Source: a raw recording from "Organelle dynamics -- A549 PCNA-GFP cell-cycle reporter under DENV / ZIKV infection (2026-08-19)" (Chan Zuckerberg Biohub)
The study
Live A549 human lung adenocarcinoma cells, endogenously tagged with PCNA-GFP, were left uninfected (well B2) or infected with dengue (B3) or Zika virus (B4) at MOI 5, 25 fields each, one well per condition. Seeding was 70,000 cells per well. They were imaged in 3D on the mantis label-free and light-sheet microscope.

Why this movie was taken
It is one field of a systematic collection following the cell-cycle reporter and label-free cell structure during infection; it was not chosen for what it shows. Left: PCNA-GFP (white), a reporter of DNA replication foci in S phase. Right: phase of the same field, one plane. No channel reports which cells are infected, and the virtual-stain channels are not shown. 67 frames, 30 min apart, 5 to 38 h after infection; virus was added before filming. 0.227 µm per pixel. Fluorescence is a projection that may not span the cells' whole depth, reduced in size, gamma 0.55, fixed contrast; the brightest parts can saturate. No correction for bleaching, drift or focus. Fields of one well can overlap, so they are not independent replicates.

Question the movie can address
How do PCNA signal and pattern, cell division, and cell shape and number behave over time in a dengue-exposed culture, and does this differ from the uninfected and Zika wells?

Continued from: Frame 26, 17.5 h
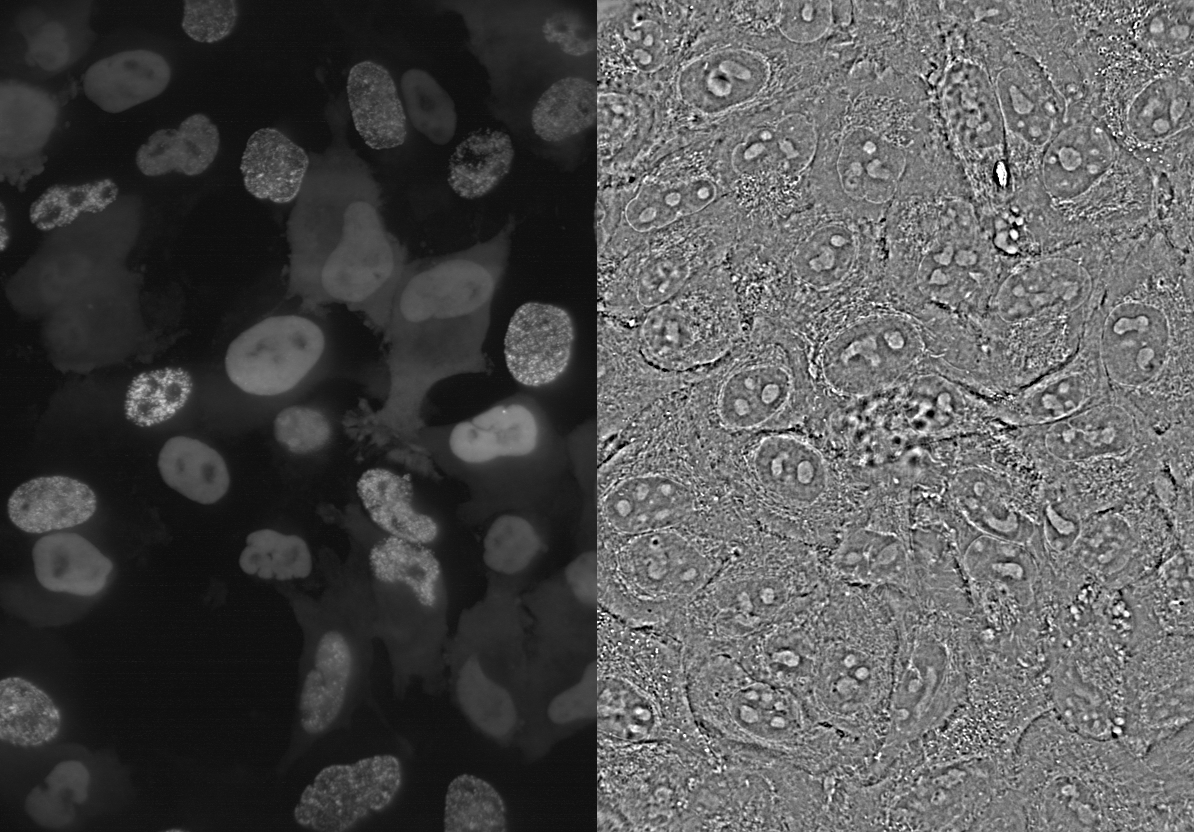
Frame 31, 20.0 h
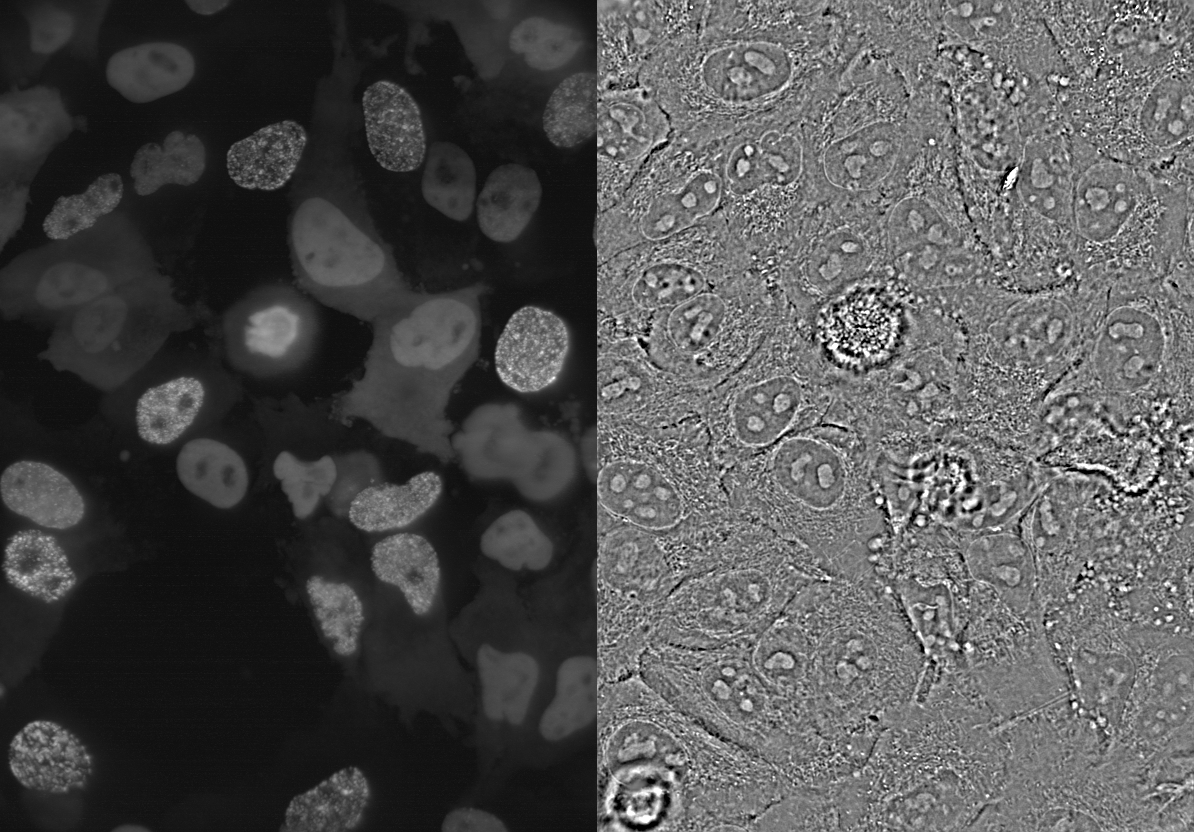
Cell death is now appearing alongside normal cycling. The large oval cell, in G2 from 14.5 h, keeps an intact nucleus to 19.0 h. By 19.5 h the cell has contracted and blebbed, and by 20.0 h PCNA is packed into a small, folded mass inside a round cell. Mitosis should instead disperse PCNA, as its neighbour does: the bright cell in G2 from 16.0 h releases PCNA by 19.5 h and is splitting at 20.0 h. The oval cell is therefore probably dying, apparently by apoptosis-like nuclear condensation.

The shrunken S-phase cell never recovers and stays small and vacuolated, supporting death. At the lower corner, a cell with a diffuse, lobed nucleus blebs at 18.0 h and becomes a refractile ball by 19.0 h with its PCNA signal lost, probably a third death.

One diffuse nucleus gains foci between 19.5 and 20.0 h, so replication still starts. Toward the upper right, however, a nucleus that gained fine foci only at about 16.5 h has lost them by 19.0 h. Other S phases here outlast 9 h, so this one probably stopped replicating rather than finished. A lobed nucleus at the edge beside it also turns even. Dengue could contribute to these changes, but infection status and uninfected controls are missing here.

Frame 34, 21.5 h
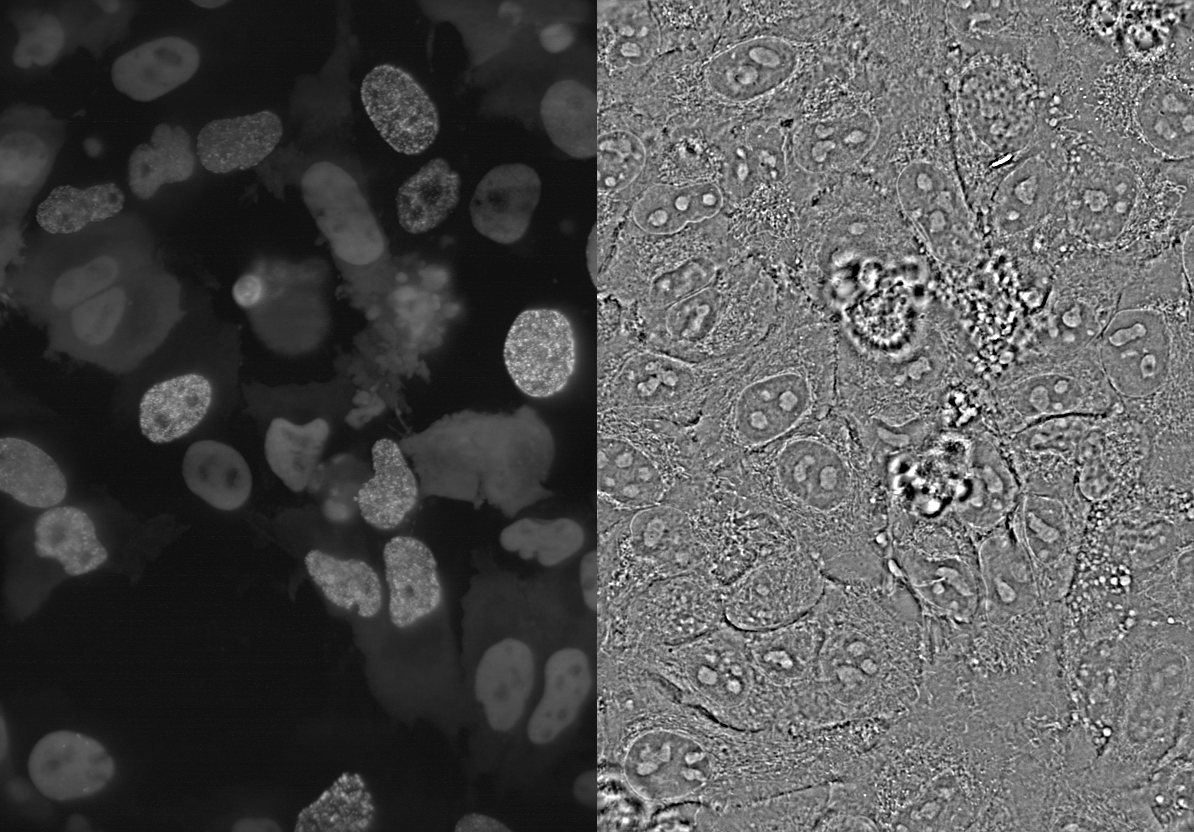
Cell death is accelerating, while replication and division go on beside it. The oval cell's packed nucleus breaks into two dense bodies by 20.5 h, then leaves one compact PCNA-bright ball beside a dim, rounded cell, which strongly supports apoptosis. The neighbouring cell with cytoplasmic PCNA is still flat with an intact nucleus at 20.5 h, blebs all over by 21.0 h and is in fragments by 21.5 h. The lobed-nucleus cell near the upper edge shrinks into a refractile cluster by 20.5 h, probably a fifth death. Its S-phase foci had faded by about 19 h, so replication failed before it collapsed. A neighbouring edge nucleus now loses its fine foci by 21.0 h, also without late-S spots. The shrunken S-phase cell breaks into small bodies.

The cell I described as splitting at 20.0 h instead respreads with PCNA throughout and no clear nuclei, so its division may have failed, or its daughters may overlap.

Another cell with almost no PCNA signal divides at 21.0 h. The lower-corner nucleus passes from large late-S spots to even G2 filling by 21.5 h, as another nucleus enters S. Dengue-linked death is plausible but unproven.

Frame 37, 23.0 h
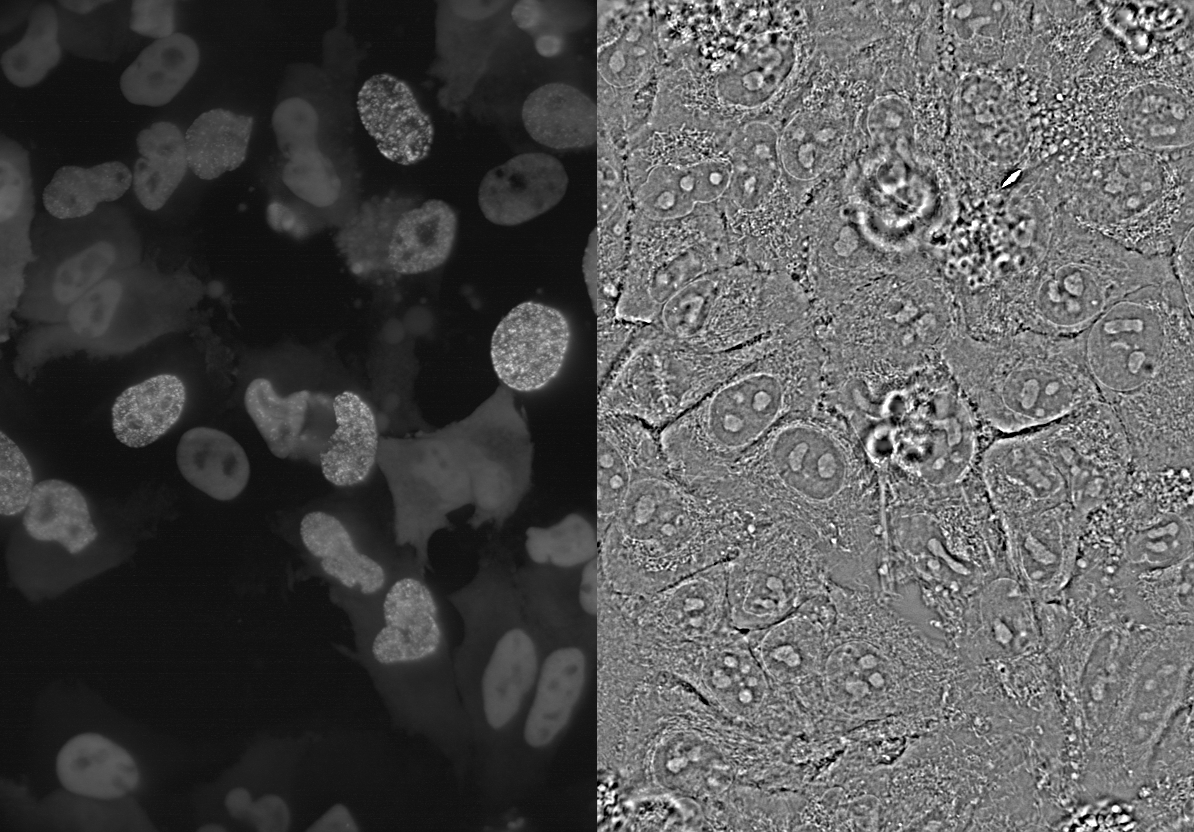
Dying cells are breaking up among neighbours that keep replicating DNA. The oval cell's compact PCNA ball persists to 22.0 h, then gives way to a dim remnant and small bodies. The fragmenting cell beside it also dims and sheds rounded PCNA-containing bodies, as expected for late apoptosis. A refractile cluster with little PCNA now lies at the upper edge, perhaps another dying cell or one that drifted in.

Next to the vacuolated corpse of the former S-phase cell, a living nucleus bends from pear to crescent but keeps its foci, so replication tolerates this deformation. The corpse may be pressing on that cell or be engulfed by it; A549 cells can probably do either.

The respread mitotic cell shows two faintly brighter nuclear areas by 23.0 h, favouring nuclear re-formation in a binucleate cell or overlapping daughters. The lower-edge nucleus gathers PCNA into large late-S spots by 22.0 h and seems to have lost them by 23.0 h. Division continues in a cell with almost no PCNA signal: at the left, its nucleoli break up by 22.5 h and phase shows an upright chromosome plate by 23.0 h, as in metaphase.

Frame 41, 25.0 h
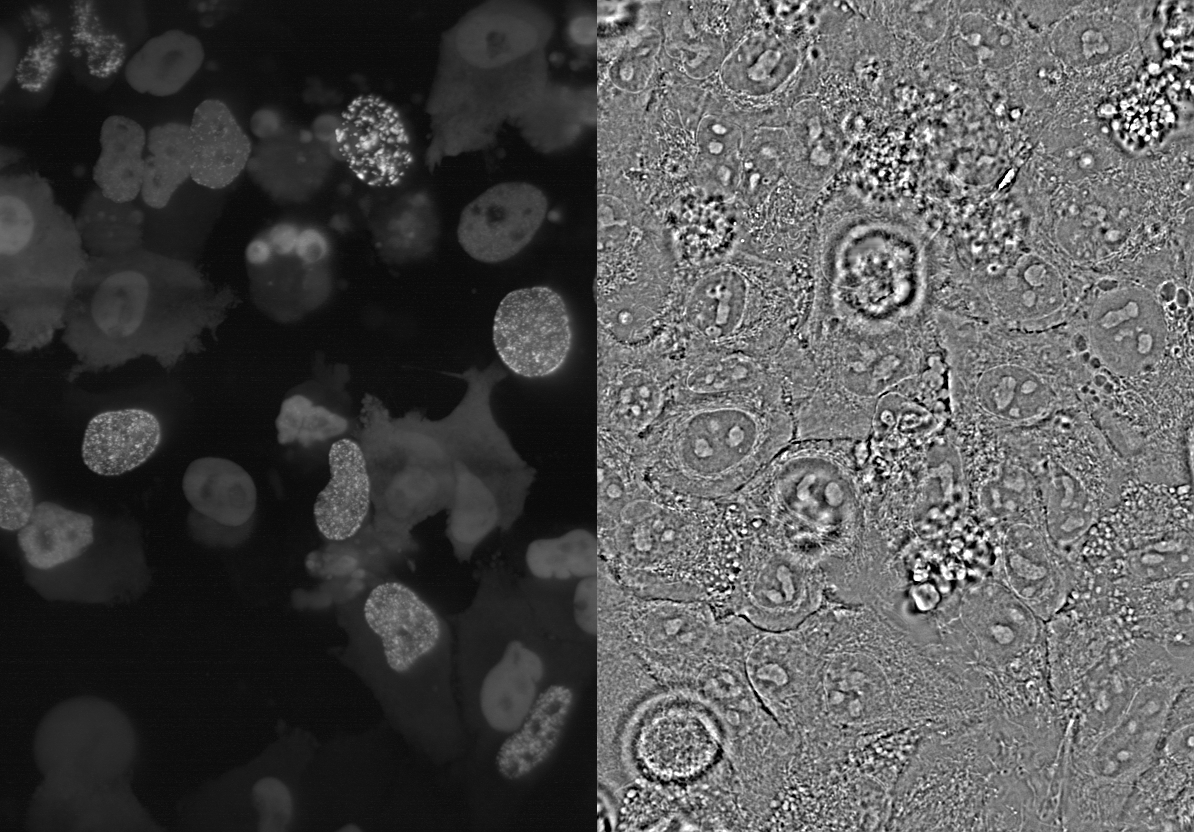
Death again takes cells straight out of S phase. The bilobed replicating nucleus loses its PCNA foci by 23.5 h, folds and shrinks at 24.0 h, and is dim debris by 25.0 h as its cell becomes a refractile cluster. Focus loss before collapse probably means forks stopped early in death. The upper-right edge nucleus that lost its foci at 21.0 h breaks down by about 24 h, fitting the same order after a longer delay. The nucleus beside the earlier fragmenting cell collapses by 24.0 h, and the lobed nuclei above the oval cell's corpse and one of the paired nuclei also break down. This clustering fits late dengue damage, but stress from dying neighbours is possible.

Clear vacuoles begin to swell around the large round replicating nucleus at the right from 24.5 h, while its foci stay strong.

Survivors keep cycling: a lower-right nucleus gains foci by 24.0 h, and the top nucleus gathers them into late-S clusters. The PCNA-poor metaphase cell has left two adjacent nuclei by 24.0 h, so it divided. The lower-left G2 cell rounds with dispersed PCNA at 24.0 h, probably in mitosis, but is undivided at 25.0 h.

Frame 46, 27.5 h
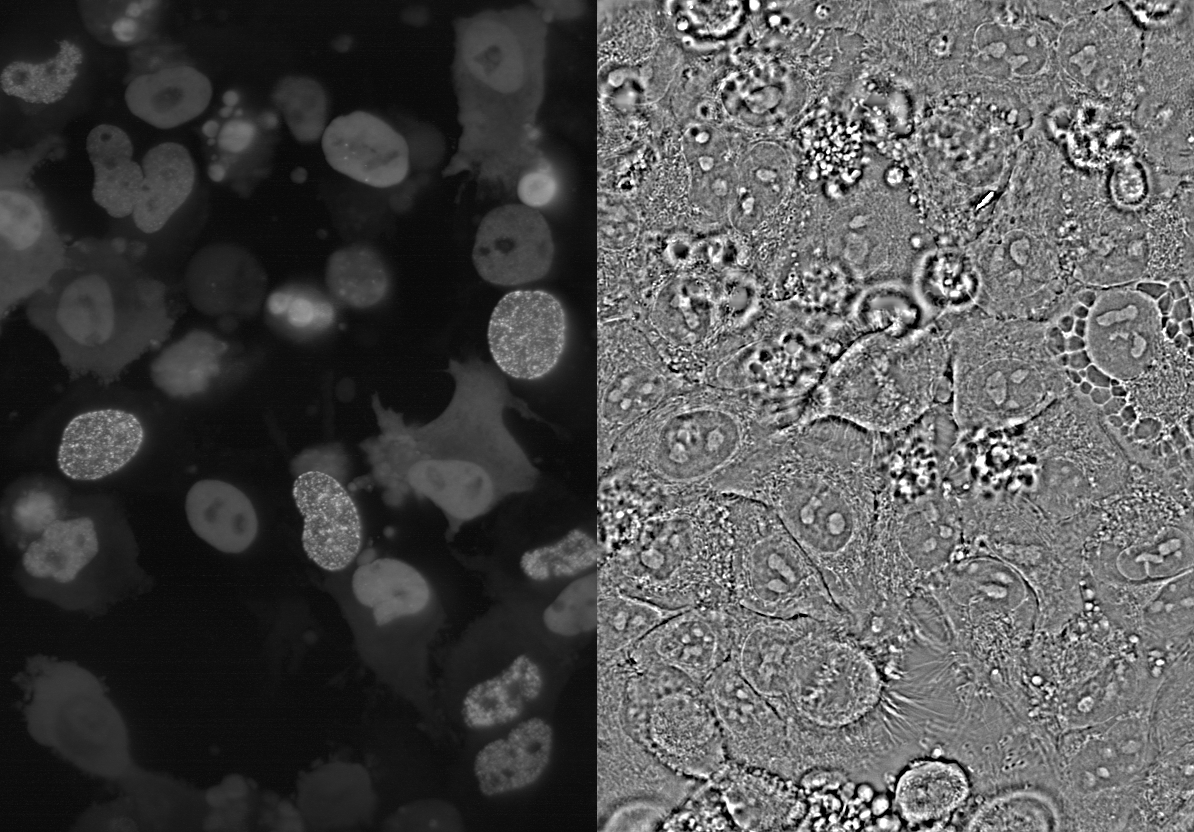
Death is now striking several replicating cells, while other cells keep cycling. At the upper left, one nucleus that has carried fine foci since about 9.5 h is intact at 26.5 h, shrunken at 27.0 h and in fragments by 27.5 h. One of the adjacent pair with coarse foci fades at 26.0 h and breaks down by 26.5 h. One of the two nuclear areas in the respread mitotic cell collapses from 26.0 h, while the other refills with PCNA. That favours overlapping daughters over a binucleate cell.

The large replicating nucleus at the right keeps its foci while the clear vacuoles around it enlarge and multiply. In other cells, Zika virus infection causes such vacuolation with ER expansion [PMC7508361], but here infection is a guess and stress is possible.

The brightest late-S nucleus, in S since about 8 h, unloads most PCNA by 26.0 h and enters G2. One of the sisters loses its foci by 26.5 h without passing through coarse spots, so completion is less certain. Two lower-right nuclei gain foci and enter S. The lower-left cell stays round for over 2 h before respreading, its division unclear. PCNA-poor cells divide readily: one splits between 26.0 and 26.5 h, and another rounds at 27.5 h with retraction fibres and a chromosome plate.

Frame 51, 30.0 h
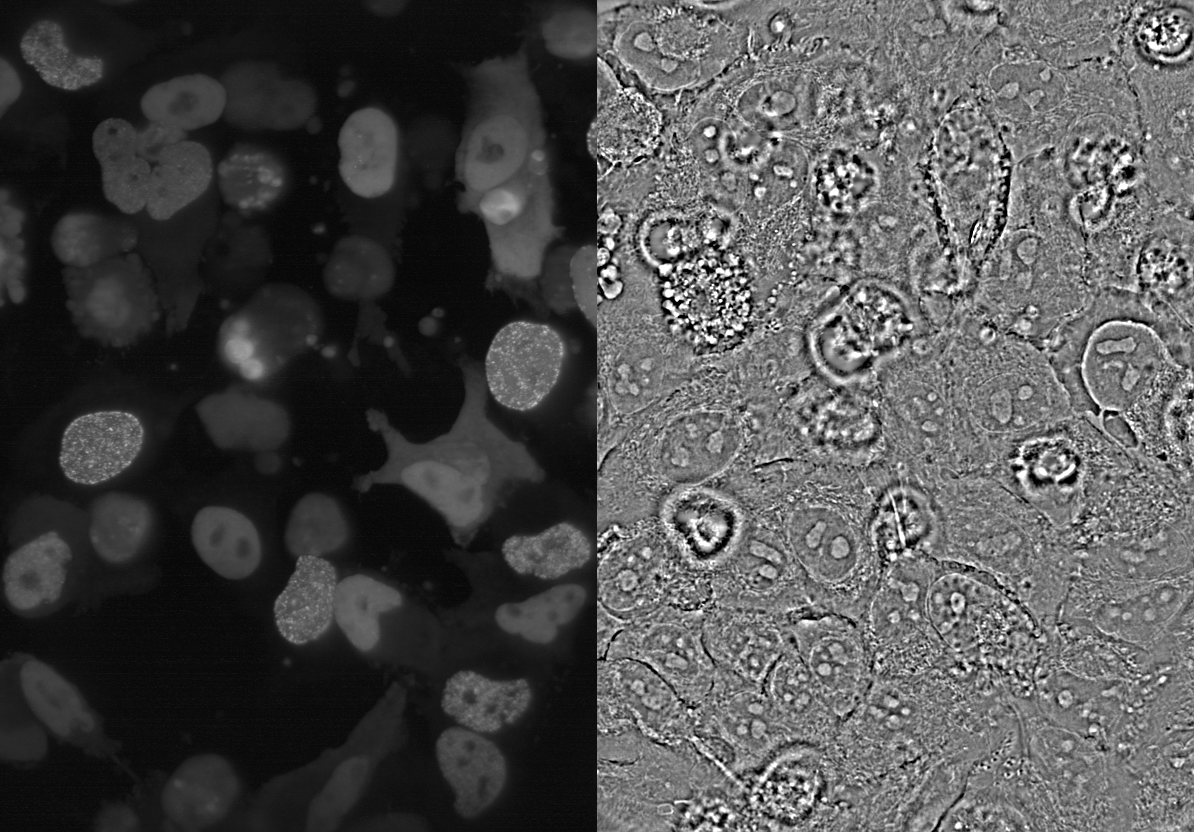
Spread, non-replicating cells keep dying, often within one 30-min step. The large diffuse nucleus above the vacuolated cell is intact at 28.5 h and reduced to dim bodies in a refractile mass by 29.0 h. It lost its foci at 19.0 h and never entered mitosis, so it was probably stalled. At the left, the flat cell with cytoplasmic PCNA and its neighbour at the edge hold intact nuclei to 29.5 h, then shrink and bleb together by 30.0 h. Local stress, shared infection or chance could explain that pairing.

The vacuoles around the replicating nucleus swell until 28.5 h, then are replaced by one smooth clear zone hugging the nucleus by 29.5 h, probably because they fused or emptied. Its foci persist, so forks tolerate this swelling for several hours.

The overlapping daughter retracts into a star shape as PCNA-bearing bodies from its dead partner gather over it, either lying on top or engulfed.

Several nuclei keep replicating. PCNA-poor cells divide twice: the metaphase cell of 27.5 h leaves two parts by 28.5 h, and its neighbour forms a plate at 28.5 h and two daughters by 29.0 h. Infection remains an unproven cause.

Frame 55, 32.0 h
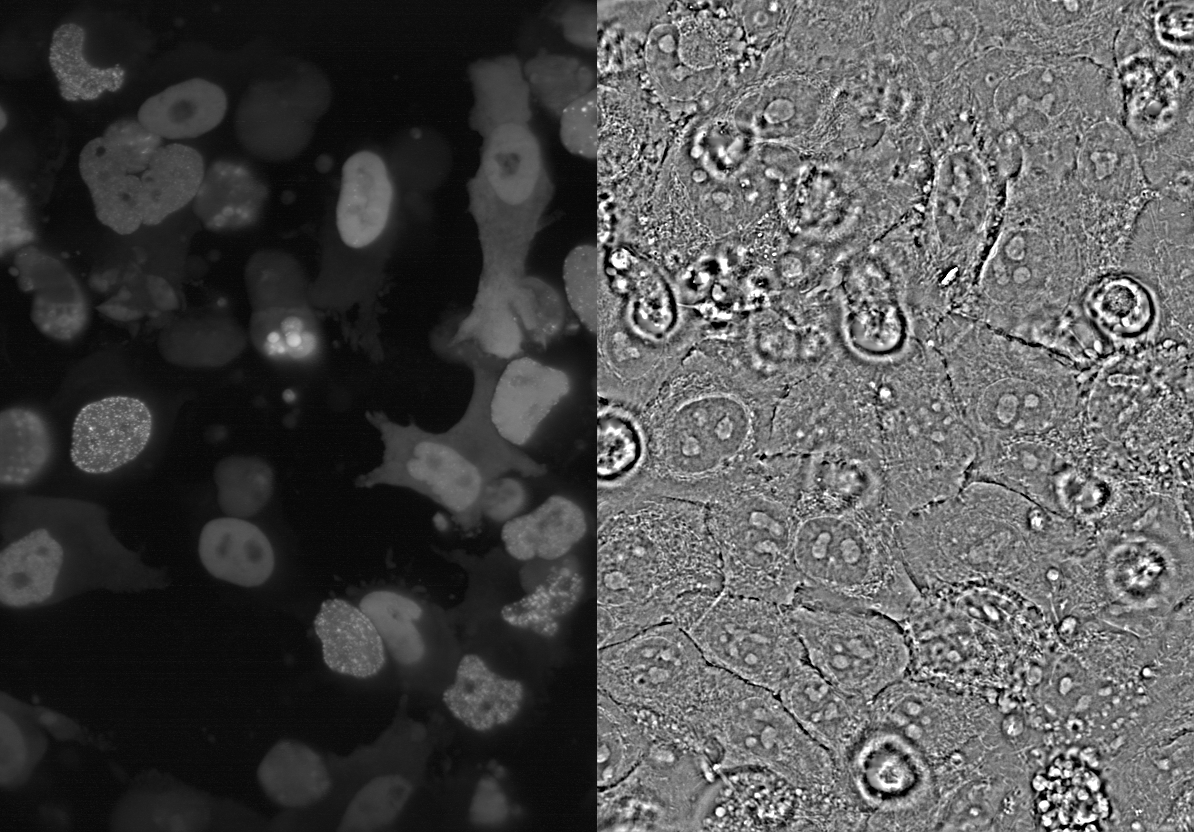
One nucleus stops showing active replication abruptly, and another cell dies. The large round nucleus above the star-shaped cell, which was ringed by vacuoles until 28.5 h, has carried fine foci since 10.0 h, about 20 h of S phase. By 30.5 h its signal is even apart from tiny points, mostly at the rim, and dark nucleoli, so the clamps have come off DNA. PCNA foci normally grow larger and brighter up to the end of S [PMC5464964], as in this film's earlier cells, but here no coarse spots came first. Fork arrest is therefore likelier than ordinary G2 entry. The nucleus turns angular by 32.0 h but is not yet fragmenting.

Near the lower right, a nucleus that entered S at 24.0 h has only faint foci by 31.0 h, shrinks by 31.5 h, and its cell is a refractile cluster at 32.0 h. The left pair does not recover, supporting death. A right-hand diffuse nucleus gains bright foci by 31.5 h, so S-phase entry continues.

The PCNA-bearing debris over the star-shaped cell moves to its edge, favouring attachment over engulfment. No clear division completes, and infection status remains unknown.

